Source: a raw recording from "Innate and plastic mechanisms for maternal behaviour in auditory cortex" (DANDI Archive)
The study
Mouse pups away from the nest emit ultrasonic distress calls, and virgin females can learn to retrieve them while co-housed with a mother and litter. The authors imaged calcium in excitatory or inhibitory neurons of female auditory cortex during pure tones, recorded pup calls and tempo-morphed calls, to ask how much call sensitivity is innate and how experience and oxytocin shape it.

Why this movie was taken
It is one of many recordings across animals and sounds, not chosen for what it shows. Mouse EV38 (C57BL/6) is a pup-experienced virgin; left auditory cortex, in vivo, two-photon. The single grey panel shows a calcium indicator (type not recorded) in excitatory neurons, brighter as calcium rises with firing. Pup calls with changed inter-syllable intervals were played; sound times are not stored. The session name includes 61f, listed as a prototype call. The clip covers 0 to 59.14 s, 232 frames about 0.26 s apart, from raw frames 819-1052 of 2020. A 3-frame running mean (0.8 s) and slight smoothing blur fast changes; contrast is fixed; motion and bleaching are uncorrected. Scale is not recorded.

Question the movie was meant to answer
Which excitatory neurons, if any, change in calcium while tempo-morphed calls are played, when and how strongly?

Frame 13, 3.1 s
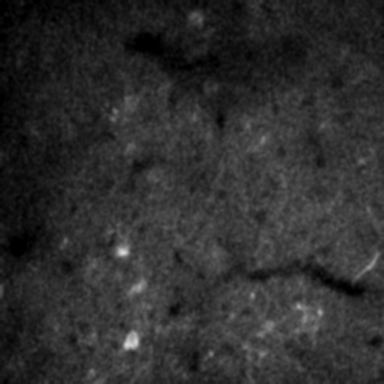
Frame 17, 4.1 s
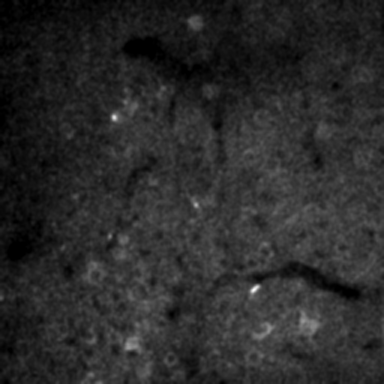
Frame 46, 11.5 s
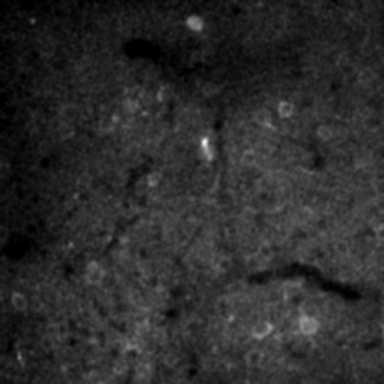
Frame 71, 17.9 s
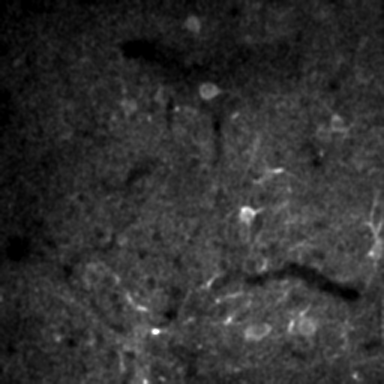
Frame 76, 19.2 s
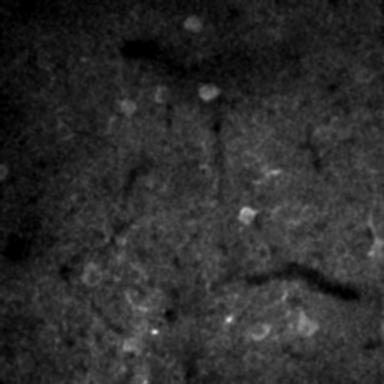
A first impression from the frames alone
Both strong bursts of one soma begin about half a second before a brain shift. By the notes' timing, this soma starts to rise at 2.3 s before movement at about 2.8 s, and at 24.1 s before movement at about 24.6 s; between these bursts it stays faint. The notes use this order to defend firing, but do not ask whether the coincidence itself means something. The cell might receive motor, arousal or startle-related input, or a sound might first excite it and then make the animal move. Shifts near 9, 20, 40 and 56 s have no comparable burst, so any link would be partial or specific to one kind of movement. The 0.8 s running mean blurs the order.

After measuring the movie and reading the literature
Cell bursts before two brain jerks, likely chance
One auditory-cortex nerve cell brightened strongly about half a second before two of seven small jerks of the brain, but in another recording none of its two strongest bursts was followed by a jerk within three seconds, so the link is most likely, though not certainly, a coincidence.

What could not be tested comes first. Sound times and body video are missing, and only 59 s of a much longer recording was available. Why this cell fired and why the brain moved are therefore untested.

What is seen: one soma at lower left has two strong bursts in the clip, and both (2 of 2) begin before a fast jerk of the brain. Undoing the three-frame mean gives a lead of about two frames, 0.5 s, in both events (one frame if only the large step of the first is counted). Reconstruction error is far smaller than these rises. Averaging did not create the order: a simulated jerk appears earlier, not later, after averaging. It is not a focus flash, since the soma lights up before the fast shift and five of seven jerks have no strong burst. However, a slow opposite drift precedes several jerks and in the first event starts before the cell does, so the cell does not clearly precede all movement.

Does the coincidence mean anything? Within the clip the evidence is mixed. The two strong bursts beat time-shifted jerks (p about 0.02-0.05) and the cell's signal is raised around movement onsets (p=0.019). These count for a link, but the cell was chosen because of those two events. Including weaker bursts gives 4 of 10 or 2 of 5, p=0.07-0.18. Across 77 bright spots, 6 of 52 burst onsets fall just before jerks against 7.9 expected, and a cell with two such bursts appears in half of shifted datasets.

A tone recording from the same mouse shows the same soma. There, 0 of its 2 strongest bursts precede a movement; the next onsets come 8.2 and 3.3 s later. At medium thresholds 0 or 1 of 6 do. This is one negative movie with few bursts and different sounds. The other four movies have no fast jerks, so they are silent on the question.

I favour chance, about 58%. A pup call that both excites the cell and triggers a twitch (20%) and a spontaneous arousal or twitch signal (18%) remain possible. The nearest paper opened, PMC13326863, already describes auditory cortex neurons tied to spontaneous or sound-triggered twitches; nothing established here goes beyond it. The source paper could not be opened, and the dataset record does not mention this. Aligning all 2020 raw frames to sound times would settle it. No claim is made beyond this one cell.

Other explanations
(1) A pup call excites the cell and also triggers a twitch, about 20%. For: sounds can trigger whisking and body twitches in mice (PMC13326863); calls were played here and tones in the other movie, so the tone negative does not exclude it. Against: 5 of 7 jerks lack the burst; slow drift starts before the cell in event 1. Needed test, alignment to sound times: cannot be run.
(2) Spontaneous twitch or arousal signal, about 18%. For: 6.3% of auditory cortex neurons are modulated by spontaneous whisking; early drift. Against: 0 of 2 strong bursts in the tone movie. Needed test, body video: cannot be run.
(3) Premotor cell, about 2%: drift begins earlier in event 1; not repeated.
(4) Motion, focus or processing artefact, about 2%: soma lights before the fast shift and 5 other jerks give no strong flash.

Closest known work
Nearest opened: PMC13326863 (passages). Same: two-photon imaging of mouse auditory cortex, single cells tied to brief twitches, some only to spontaneous or only to sound-triggered ones. Differs: filmed movement, many events, 6,359 neurons. Left as new: only one cell's two bursts before brain jerks, which is not established as a link. PMC10499203 (opened, passages): heterogeneous locomotion-related activity of layer 2/3 excitatory cells; differs in using running. PMC9905016 (not opened, abstract): sound-evoked activity in visual cortex predicted by small body movements. PMC4248668 could not be opened. PMC8387235 (opened; passages found not relevant).

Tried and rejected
Order made by averaging: both signals share the 3-frame mean; a simulated jerk showed averaging moves movement onset earlier, not later, and un-averaging keeps the order. Motion or focus flash: rejected. First ROI was off the cell centre and replaced. Population lead: not found here or in the tone movie. Trial period by folding at 30-59 frames: no local peak; whole-field autocorrelation gave only weak peaks. Excerpting: the 59 s clip could make a chance pairing look exclusive; not testable without the other frames. Whole-field signal rises with several jerks and also without them; cell-neuropil correlation is only 0.20.

